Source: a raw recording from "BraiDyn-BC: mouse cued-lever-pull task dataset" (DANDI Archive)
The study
The collection links wide-field calcium imaging of the mouse dorsal cortex to behaviour over 15 sessions of learning a tone-cued lever pull for water. The same mice were also imaged at rest and, after training, under anaesthesia during sensory stimulation.

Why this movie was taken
It is one of the sensory-stimulation recordings, and was not chosen for what it shows, so it may be uneventful. Head-fixed female mouse VG1-GC#66 (VGluT1-Cre::Ai162, 158 days old), anaesthetised. GCaMP6s in excitatory neurons reports population calcium activity, not single cells, through the intact skull. Olfactory bulbs at top, visual cortex at bottom, left hemisphere on the left; the picture may be rotated or mirrored. Left panel: blue-excited fluorescence, fixed contrast. Right panel: blue dF/F minus violet (calcium-insensitive) dF/F, which reduces blood-flow signals, though some remain on vessels; baseline is each pixel's 25th percentile in the clip; black -5.3%, white +32.7%. Excerpt of 59.4 s, 199 frames, each averaging 9 raw frames (about 0.3 s). Motion-corrected by the authors; bleaching not corrected. Scale not recorded. White noise 3.9-4.9, 30.9-31.9 and 58.6-59.6 s (clip ends during the last); right whisker pad vibration 12.5-13.5 and 39.0-40.0 s; flashing light to the left eye 21.2-22.2 and 49.0-50.0 s.

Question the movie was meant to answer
How does activity across the dorsal cortex vary over time under anaesthesia, and does it change, and where, with each kind of stimulus?

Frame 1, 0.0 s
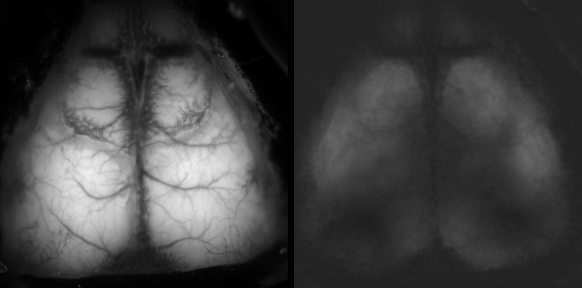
The dorsal cortex is a sheet of connected areas: frontal motor fields behind the olfactory bulbs, somatosensory cortex laterally, retrosplenial cortex along the midline and visual cortex at the back. Excitatory neurons here carry GCaMP6s, which fluoresces more when spiking lets calcium in, so each point sums many cell bodies and their neuropil. Raw brightness also reflects expression, illumination and overlying vessels, so the corrected dF/F is the better guide to activity. Sensory input normally arrives through thalamic relays, mostly crossed for whiskers and vision, and spreads through corticocortical and callosal axons. Noise, right-whisker vibration and light to the left eye will test whether these routes still drive cortex under anaesthesia. From other work, whisker and visual responses should favour the left barrel and right visual cortex; auditory cortex lies at the far lateral edge and may be poorly seen.

No stimulus has yet been given, but the cortex is not silent. Frontal cortex and a lateral, probably somatosensory, band are moderately active in both hemispheres, more strongly in the right lateral cortex, while central and posterolateral cortex stays near baseline and posteromedial cortex is only slightly raised. This bilateral pattern suggests spontaneous, callosally or subcortically coordinated activity, perhaps part of an anaesthetic slow wave; one frame cannot show whether it is rising, falling or travelling.

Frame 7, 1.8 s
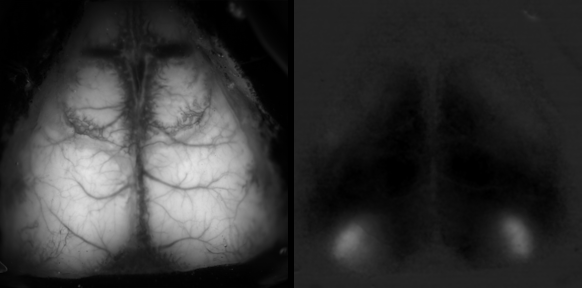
The anaesthetised cortex switches spontaneously from a frontal-lateral active state to a visual one, before any stimulus. Frontal and lateral somatosensory cortex hold their activity until about 0.6 s, then fade to near baseline by 1.5-1.8 s. Medial and central areas fall earlier, now below their own 25th-percentile baseline. This probably reflects a down state, in which excitatory neurons are hyperpolarised and nearly silent; GCaMP6s decays slowly, so spiking likely stopped before the signal faded.

Meanwhile, posterior cortex becomes broadly active by 0.6 s, and from 0.9 s this activity condenses into two strengthening posterolateral foci, probably in visual cortex, where the signal was near baseline at the start. Because the foci arise while the frontal band is still active and the cortex between them stays quiet, a continuous front sweeping backwards is unlikely. Their near-synchronous, mirrored rise suggests callosal coupling or shared thalamic drive. Responses to light must therefore be judged against spontaneous visual events like this.

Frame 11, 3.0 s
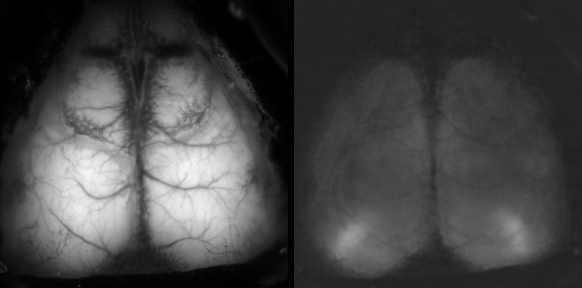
The anaesthetised cortex leaves its quiet phase and enters a broad active state, still before any stimulus. Frontal-lateral cortex and a medial strip, including posteromedial cortex, turn upward together at 2.1 s. The frontal-lateral band passes baseline first, clearly by 2.4 s, partly because it had fallen less far; medial cortex follows from a deeper trough. The strip between somatosensory cortex and the visual foci turns last and recovers by 2.7-3.0 s. By 3.0 s nearly the whole dorsal cortex is moderately raised, with little left-right difference. This regional staggering argues against a change in illumination; the midline sinus cannot settle it, because its signal rises too, probably from light scattered by neighbouring cortex.

This looks like a spontaneous down-to-up transition, probably recruited through recurrent excitation, with thalamic or callosal input aligning the hemispheres. Simultaneous frontal and medial onsets make a single travelling front unlikely.

The visual foci strengthen to become the most active sites, about 16-17% at their peaks, while neighbouring cortex activates around them. The coming noise will therefore meet an already active cortex.

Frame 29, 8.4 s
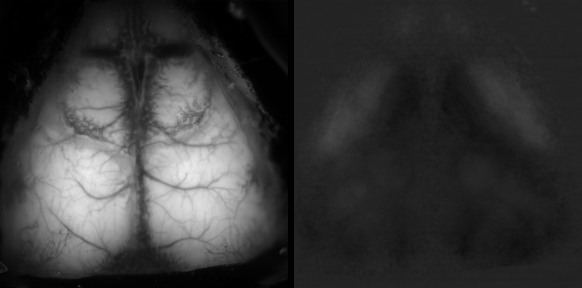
The anaesthetised cortex keeps cycling between widespread activity and quiet, with no clear response to the noise. As the noise starts at 3.9 s, posterior cortex has already dropped from its 3.0-3.3 s peak while medial frontal cortex is still active, so the noise meets a partly collapsing active state, not the uniformly active one I anticipated. Lateral cortex is active then, slightly more on the right. The frontal-lateral band strengthens through the noise to about 6-8% on both sides by 4.5 s, but its rise began at 3.6-3.9 s, before onset, which weakens an auditory reading.

By 4.8 s posterior cortex is below baseline while the frontal-lateral band stays raised. Nearly the whole dorsal cortex is active again at 5.7 s, about 0.8 s after the noise ends. The noise could have shifted its timing, but a similar event arose unprompted at 3.0 s. Activity then shifts to central and parietal-somatosensory cortex, which peaks near 15% at 6.9 s with little frontal activity, lingers in paired central patches, probably limb or trunk somatosensory cortex (7.5 s), and largely collapses by 8.4 s, again sparing the frontal-lateral band. This recurring layout suggests regionally staggered slow-wave transitions, coordinated across hemispheres.

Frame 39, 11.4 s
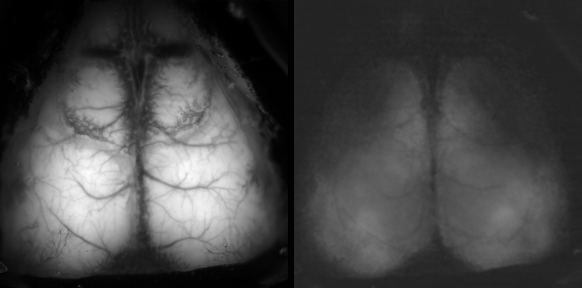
The anaesthetised cortex falls into its deepest, most widespread quiet state so far, then reactivates spontaneously. The frontal-lateral band, spared at 8.4 s, loses its activity by 9.0 s, and by 9.3-9.6 s nearly all dorsal cortex on both sides is below baseline. The regionally ordered loss and recovery supports a neuronal down state, probably a synchronised withdrawal of recurrent and thalamocortical drive.

The frontal-lateral band turns first, returning to near baseline by 9.9 s, while central and posterior cortex is still at its lowest, but it goes no further. Medial cortex, probably including retrosplenial cortex, then overtakes it and leads the strong rise by 10.5 s while lateral patches lag; posterior cortex follows at 10.8 s, and paired visual foci strengthen by 11.4 s. Frontal cells may therefore escape silence first without igniting their own up state, which resembles the frontal lead at 2.4 s at onset but not in what follows; the strong event is carried by a medial and posterior network. With no stimulus present, the coming whisker vibration will meet active posterior-medial cortex but a weakly active frontal-lateral band.

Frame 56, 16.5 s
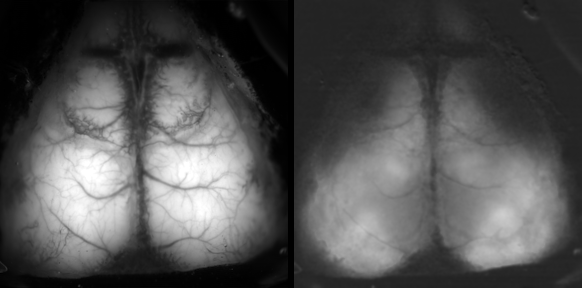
The whisker vibration does not evoke a clear contralateral response; the cortex continues its slow cycling through it. A posterior-to-central sequence is already under way: visual cortex peaks at 12.0 s and is falling by 12.3 s, before the stimulus, parietal cortex crests at 12.0-12.3 s, and the paired central patches, climbing steadily since 10.5 s, crest at 12.6 s as vibration begins. Most of this activity collapses by 13.2 s. The central patches outlast the rest, more strongly on the left. That side fits right-whisker input, but the patches rise on both sides, lie medial to the expected barrel field, and keep a similar left bias at 14.7-16.5 s, so persistence of a spontaneous event is likelier. A small response riding on the crest remains possible.

At 13.8 s frontal-lateral cortex sinks well below baseline while posteromedial and visual cortex is already slightly raised. Central cortex recovers by 14.7 s, with the frontal band rising alongside it; by 15.6 s visual cortex strengthens as posteromedial, probably retrosplenial, cortex dips. By 16.5 s posterior and central cortex are strongly active, yet frontal-lateral cortex has faded again. The two sets of areas therefore part company at times but not throughout, which suggests separate networks with different phases, each aligned across hemispheres.

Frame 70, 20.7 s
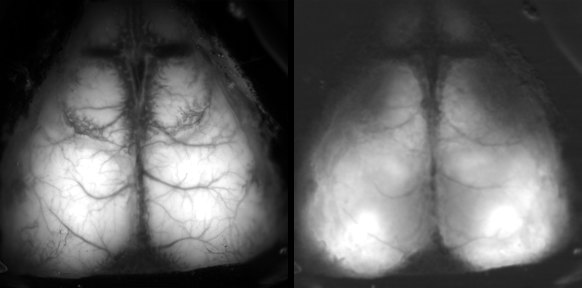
The anaesthetised cortex enters a sustained posterior active state, and visual cortex produces its strongest event so far before the light comes on. The paired visual foci strengthen to 17.7 s, when the right one already touches the top of the display range, weaken by 18.6 s, mainly on the left (about 31 to 22%), then climb again from 18.9 s until both are saturated at 20.7 s. Unlike earlier cycles, visual and lateral parietal cortex never fall back to baseline between peaks. Successive bursts probably arrive before GCaMP6s has decayed, so calcium signals summate, although more continuous spiking could look similar.

Frontal-lateral cortex recovers on both sides as the visual foci weaken, then fades as they surge again, though it stays above baseline; in this stretch the two networks do move in opposition. Posteromedial, probably retrosplenial, cortex dips at 18.3-18.6 s while the central patches remain active, so it follows yet another phase.

The right visual focus is often the stronger one even without a stimulus. A right-sided bias during left-eye light will therefore be weak evidence by itself, and display saturation could hide a further rise.

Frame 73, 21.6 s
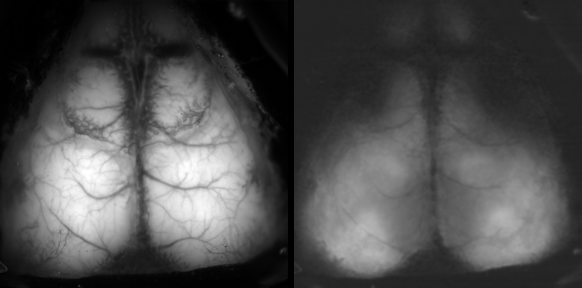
The cortex comes down from its strongest visual event as the left-eye light turns on, and no light-evoked rise is visible. Activity is at a plateau until light onset: during the 0.3 s that includes it (21.0-21.3 s), half the cortex dips slightly, the right posterior visual area among it, while left visual and posteromedial cortex still edges up. In the next 0.3 s every region falls, and by 21.6 s mean cortical signal has almost halved. Right visual cortex, where crossed input from the left eye should favour a response, is not spared; it falls slightly ahead of the left.

This probably reflects a synchronised drop in excitatory firing, perhaps as adaptation and synaptic depression end the prolonged active state. Posterior cortex remains well above baseline, probably partly because GCaMP6s clears slowly, while frontal-lateral cortex sinks almost to baseline, so this time the two networks fall together rather than in opposition.

The collapse starts too close to light onset for these averages to order the two. Light could have ended the up state, as sensory input can in other preparations, or the timing could be chance. A small evoked response could be hidden in the decay.

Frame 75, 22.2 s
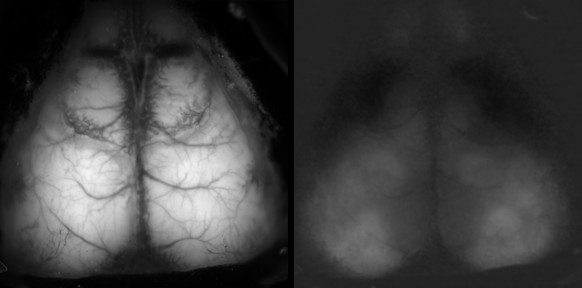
The cortex keeps dimming through the 1 s of flashing, and the light has evoked no visible rise by its end. Right visual cortex, the expected target of crossed left-eye input, fades in step with the left. Its earlier advantage has gone: the two visual foci are equal by 22.2 s, and the posterior part of visual cortex is stronger on the left.

The visual foci and paired central patches keep their layout as they dim, with the visual signal roughly halving in 0.6 s. That fits spiking having largely stopped, leaving calcium to clear and GCaMP6s to release it, rather than activity moving elsewhere. Posterior cortex is therefore probably quieter than its remaining signal, still about 10% in the foci, suggests. Frontal-lateral cortex, which had less signal left, drops well below baseline on both sides, consistent with a shared fall in firing.

Anaesthesia may weaken thalamic relay, or the light may have met a refractory cortex: in mice under isoflurane, evoked slow waves become unreliable within about 2 s of a spontaneous one (PMC9722264). A small response hidden in the decay, or a delayed one, remains possible.

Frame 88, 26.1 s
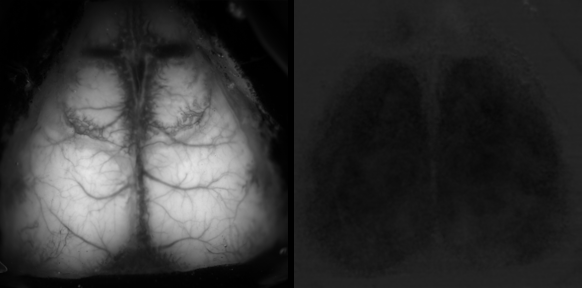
The cortex reactivates just after the light, then falls into a widespread quiet state, somewhat shallower than the one near 9.6 s. By 22.8 s visual cortex and a medial strip, probably retrosplenial, are rising again, and both peak around 23.4 s. A delayed or light-off response is possible, but the left visual focus is now the stronger one, opposite to the crossed input expected from the left eye, and left posterior cortex also starts first. The medial-posterior layout also resembles the unprompted event near 10.5 s, so a spontaneous up state is likelier.

Activity then shifts forward. The paired central patches crest at 23.7 s and stand out at 24.0 s; by 24.9 s posterior cortex has largely faded while frontal and lateral cortex become modestly active on both sides, again suggesting networks that activate in sequence. By 26.1 s nearly all dorsal cortex is below baseline, on average by a little over 2%, consistent with a shared down state as recurrent and thalamocortical drive is lost.

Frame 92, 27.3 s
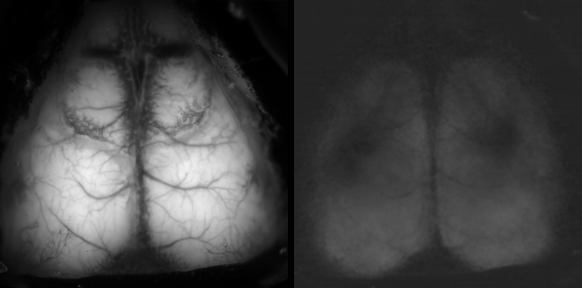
The anaesthetised cortex leaves its quiet state through a spontaneous up state that starts frontally, more than 4 s after the light ended. Most areas are still silent at 26.4 s, though right frontal-lateral cortex has begun to lift. By 26.7 s the frontal-lateral band has risen on both sides, more strongly on the right, where it reaches further along lateral cortex, while central and posterior cortex stays well below baseline. Medial and posterior cortex then climbs steeply, and by 27.3 s visual cortex is the most active region while the frontal band has evened out with its surroundings.

This frontal lead repeats the order at 2.4 s and the weak frontal recovery at 9.9 s; in mice under isoflurane, most spontaneous slow waves also run from front to back (PMC9722264). Paired patches, probably in somatosensory cortex, lag near baseline even at 27.3 s, although they lie between the frontal band and visual cortex. Activity therefore probably reached the back by a medial route, long-range axons or shared thalamic drive, rather than as one uniform front. The patches may be more refractory or receive weaker drive.

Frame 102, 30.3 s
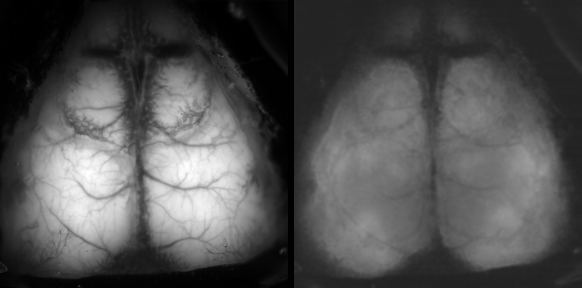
The anaesthetised cortex passes through a posterior-to-anterolateral sequence, then enters a global up state before the second noise at 30.9 s. By 27.9 s the lagging somatosensory patches have caught up and the visual foci are strengthening, while frontal-lateral cortex has dropped to near or below baseline, again in opposition. Posteromedial, probably retrosplenial, cortex quiets first, by 28.8 s, while the visual foci are still strong. By 29.7 s the quiet zone has widened to include much of visual and central cortex, just as lateral somatosensory and frontal cortex strengthen on both sides.

This looks like a silencing front moving outward from the posterior midline while activity shifts forward and laterally, perhaps through corticocortical drive, though staggered thalamic input could produce the same order. By 30.3 s nearly the whole cortex is active again, too broadly and quickly to trace a starting point.

Lateral cortex, near the auditory edge, is already raised, so an upcoming noise response there will be hard to separate.

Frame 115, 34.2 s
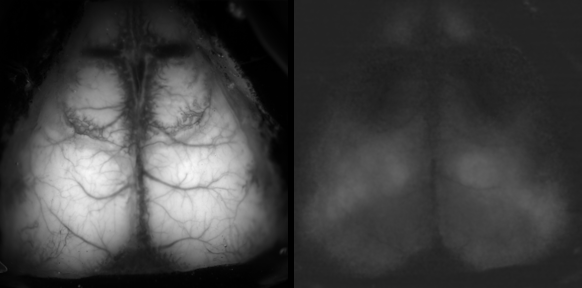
The second noise coincides with a posterior surge, but the cortex probably generated it itself. Posterolateral cortex is already highly active at noise onset (30.9 s), more so on the right. By 31.5 s visual, medial and central cortex have strengthened on both sides while frontal-lateral cortex falls, a decline that began before the noise. The peak, at 31.8 s, lies in the visual foci rather than at the far lateral auditory edge, and posterior cortex fell during the first noise, so a reliable auditory response is not supported. Noise could still have boosted an up state already under way.

Posteromedial, probably retrosplenial, cortex dips at 32.4-32.7 s while the visual foci persist and frontal cortex recovers, then rises again by 33.3 s. The foci fade by 33.6 s, as the central patches and an adjoining oblique lateral band briefly strengthen and frontal-lateral cortex drops again. By 34.2 s the patches and band have halved and frontal cortex is below baseline. The olfactory bulbs stay slightly raised, so this is probably a cortical down state. Unlike the silencing at 28.8-29.7 s, it begins in frontal and visual cortex, and the central strip is the last to go.

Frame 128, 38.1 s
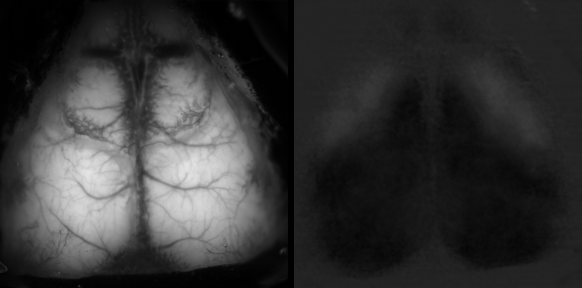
The cortex falls silent, produces a weak posterior-medial up state, then drops into another deep quiet phase, all without a stimulus. The central patches fade through 34.8 s, and by 35.4 s most cortex is below baseline. The frontal-lateral band has by then returned to about baseline, and the clearest new activity is a small focus at the back of left visual cortex, with a fainter left lateral band. By 36.0 s medial and posterior cortex is active on both sides. This event therefore probably began locally on the left and recruited the right within about 0.6 s, perhaps across the callosum, though thalamic drive that reached the left first could look the same.

Frontal-lateral cortex, despite its early recovery, joins little and is well below baseline by 36.9 s. Posterolateral visual cortex weakens while the medial strip persists, so silencing does not always begin posteromedially. At 38.1 s posterior and central cortex is deeply quiet while the frontal-lateral band is raised bilaterally, a rise that began by 37.5 s. Right-whisker vibration at 39.0 s may thus meet a quieter background, where a response could be easier to see.

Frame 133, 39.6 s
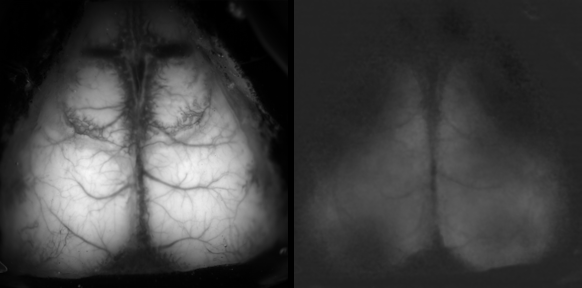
The cortex falls into a brief global down state, then reactivates around right-whisker vibration onset, so a triggered up state is possible but unproven. The frontal-lateral band loses its activity by 38.4 s, and by 38.7 s nearly all dorsal cortex is below baseline. In that last interval before the stimulus the back of right visual cortex has already turned upward, by about 0.7%, while the rest of the cortex is still sinking. By 39.0-39.3 s medial cortex has climbed to near baseline, and it is clearly active with much of posterior cortex by 39.3 s. The early right posterior turn suggests that recovery was already starting, although each frame averages 0.3 s.

The layout also argues against a focal whisker response: left lateral somatosensory cortex, the expected target, is among the last areas to recover, and activity is stronger in right posterior cortex. A medial lead also occurred unprompted near 10.5 s. Vibration could still have tipped a recovering network into firing through diffuse thalamocortical drive.

Left visual cortex takes only a weak part by 39.6 s, perhaps because it is more refractory, while frontal-lateral cortex stays near or below baseline.

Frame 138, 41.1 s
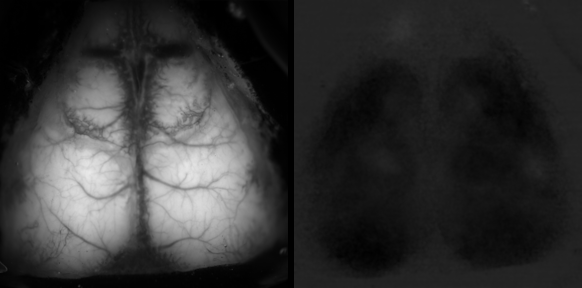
The whisker-timed up state peaks near 39.6-39.9 s, then collapses into another quiet phase without a clear left-sided whisker response. Visual cortex goes quiet first: right visual cortex dims by 39.9-40.2 s, and left visual cortex, which largely missed this up state, sinks below baseline, perhaps because it was still refractory.

As the rest fades, activity persists in paired medial frontal patches and in a compact right lateral focus, probably lateral somatosensory or neighbouring auditory cortex, which stands out at 40.2-40.5 s. The matching left site is active too but only about half as strongly, and the right has led since 39.0 s. This focus lies on the same side as the vibrated whiskers, so the crossed whisker route does not readily explain it. A local up state that outlasts its surroundings is likelier, though an indirect or sound-driven effect is possible.

By 41.1 s nearly all dorsal cortex is below baseline, with faint left central and right lateral remnants. The left olfactory bulb is slightly raised, supporting a cortical down state rather than a global signal loss.

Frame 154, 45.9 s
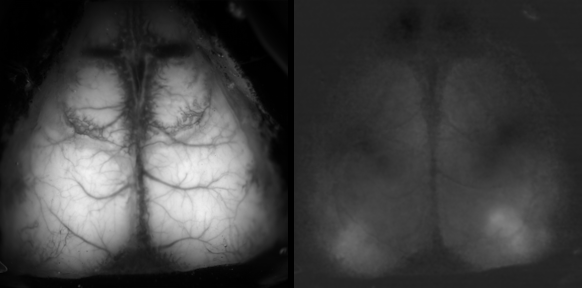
The anaesthetised cortex passes through its most complete quiet state so far, then rebuilds activity from separate sites, with no stimulus. By 41.7-42.0 s the paired central patches, probably limb or trunk somatosensory cortex, brighten on both sides, more on the left, while their surroundings sink further. This suggests a local up state, probably aligned through callosal or shared thalamic input, that fails to recruit neighbouring cortex. By 42.6 s they have almost faded, and about a third of the cortex is at the display floor, which hides how deep the down state goes.

Frontal-lateral and posterior-medial cortex recover by 43.5 s, while the oblique somatosensory band between them remains silent. The frontal band and visual foci then rise together by 44.4 s, so they are not obliged to alternate; frontal-lateral activity fades as the foci strengthen at 45.0 s. By 45.9 s medial cortex has joined on both sides, but lateral somatosensory patches still lag, again favouring a medial or long-range route around them. The right visual focus leads before the next left-eye light.

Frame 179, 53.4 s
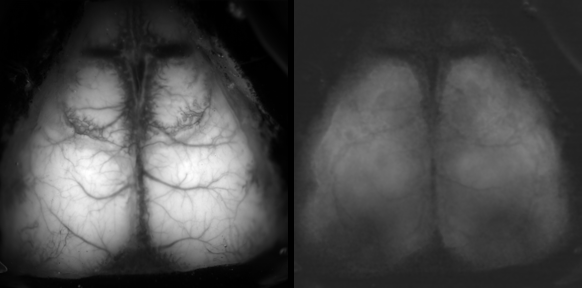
The frontal-lateral band enters its longest and strongest active state of the clip, staying at roughly 6-12% from 46.8 s to the end of this interval while the rest of the cortex cycles behind it. This mirrors the sustained posterior state before the first light, and probably again reflects firing that resumes before GCaMP6s has decayed. Behind it, broad up states that include the paired central patches (47.1, 48.9, 51.0, 53.4 s) alternate with phases in which the frontal-lateral band is almost alone (48.0, 49.8 and, most sharply, 52.2 s).

The second left-eye light also fails to produce a visible visual response. It arrives at the crest of an up state; visual cortex then falls on both sides and is below baseline by 49.8 s, 0.8 s into the flashing. The right side, the expected target, had lost its earlier lead by 48.0 s while a left posterior focus lingered, and its small rise to 48.9 s began before the light. As with the first light, a collapse follows onset within about 0.5 s, which may be chance or early termination of an up state; two trials cannot tell. The event at 50.4-51.0 s could be a delayed light response, but it favours central and lateral cortex, and similar events recur without light. Visual cortex joins the 53.4 s event only weakly.

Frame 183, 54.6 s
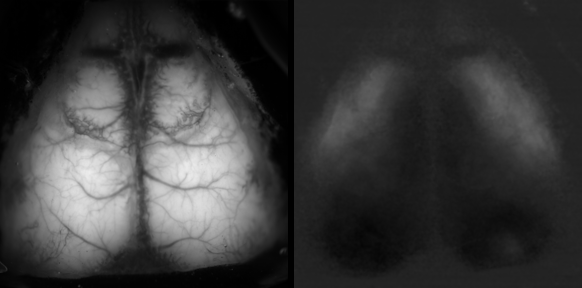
The anaesthetised cortex shuts down from its midline and back while frontal-lateral cortex stays active longest, again without a stimulus. Medial and retrosplenial cortex fades first (53.7-54.0 s), the paired central patches follow by 54.3 s, and by 54.6 s only a band on each side remains, slightly stronger on the right. GCaMP6s in the central patches loses almost all its signal within about 0.9 s, whereas the frontal band loses only about a third from 53.7 to 54.6 s. Both carry the same indicator, so the band's slower decline probably reflects continued but waning spiking. Recurrent excitation or local thalamic drive could sustain it while neighbouring networks enter a down state. The strong regional differences in timing support a neuronal cause.

Visual cortex, barely active at 53.4 s, sinks well below baseline. The exception is a small right visual focus that emerges by 53.7-54.0 s and fades by 54.6 s without a clear left partner. Coming more than 3 s after the light ended, it is probably a spontaneous local event that failed to recruit its surroundings.

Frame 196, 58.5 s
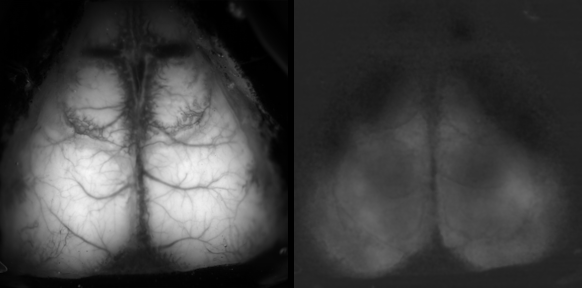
The anaesthetised cortex completes its shutdown, makes a weak medial up state, then a stronger posterior one as the last noise approaches. The frontal-lateral band loses most of its activity by 55.2 s, and by 55.8 s nearly all dorsal cortex is below baseline, so its networks outlast the others only briefly. By 56.4 s medial cortex, probably including retrosplenial, is active on both sides, but right visual cortex stays silent and the event fades by 57.3 s, probably because it recruited too few neighbours to sustain recurrent firing.

The paired central patches then become the quietest areas at 57.9 s, while left posterior cortex is already slightly raised. By 58.5 s medial, parietal and visual cortex are active bilaterally, with a lateral parietal focus stronger on the right, while frontal-lateral cortex falls below baseline, in opposition again. The central patches remain weaker than their surroundings, perhaps still refractory. Noise starts at 58.6 s; this averaged frame may just include its onset, but the earlier left-sided rise favours a spontaneous start.

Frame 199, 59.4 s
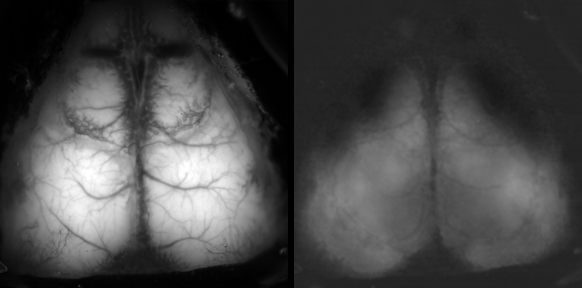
The up state that was already under way spreads into central cortex during the last noise, again without a distinct auditory response. From 58.5 to 59.1 s, parietal, visual and far lateral cortex strengthen on both sides; the right lateral parietal focus and a left focus at the border of parietal and visual cortex reach the same level, about 15%. The paired central patches, quietest at first, catch up by 59.1 s and stand out by 59.4 s, so they were delayed rather than left out, consistent with slower recovery or later recurrent recruitment. Visual and posteromedial, probably retrosplenial, cortex begins to dim at 59.4 s, as in earlier sequences, while medial frontal cortex keeps rising and frontal-lateral cortex stays near or below baseline.

The noise could have boosted this event, including at the lateral auditory edge, but the broad layout was set beforehand. Across the clip, no stimulus evoked a repeatable, localised response; spontaneous, largely bilateral slow cycling dominated. With two or three trials per stimulus, small responses cannot be excluded without averaging more trials.

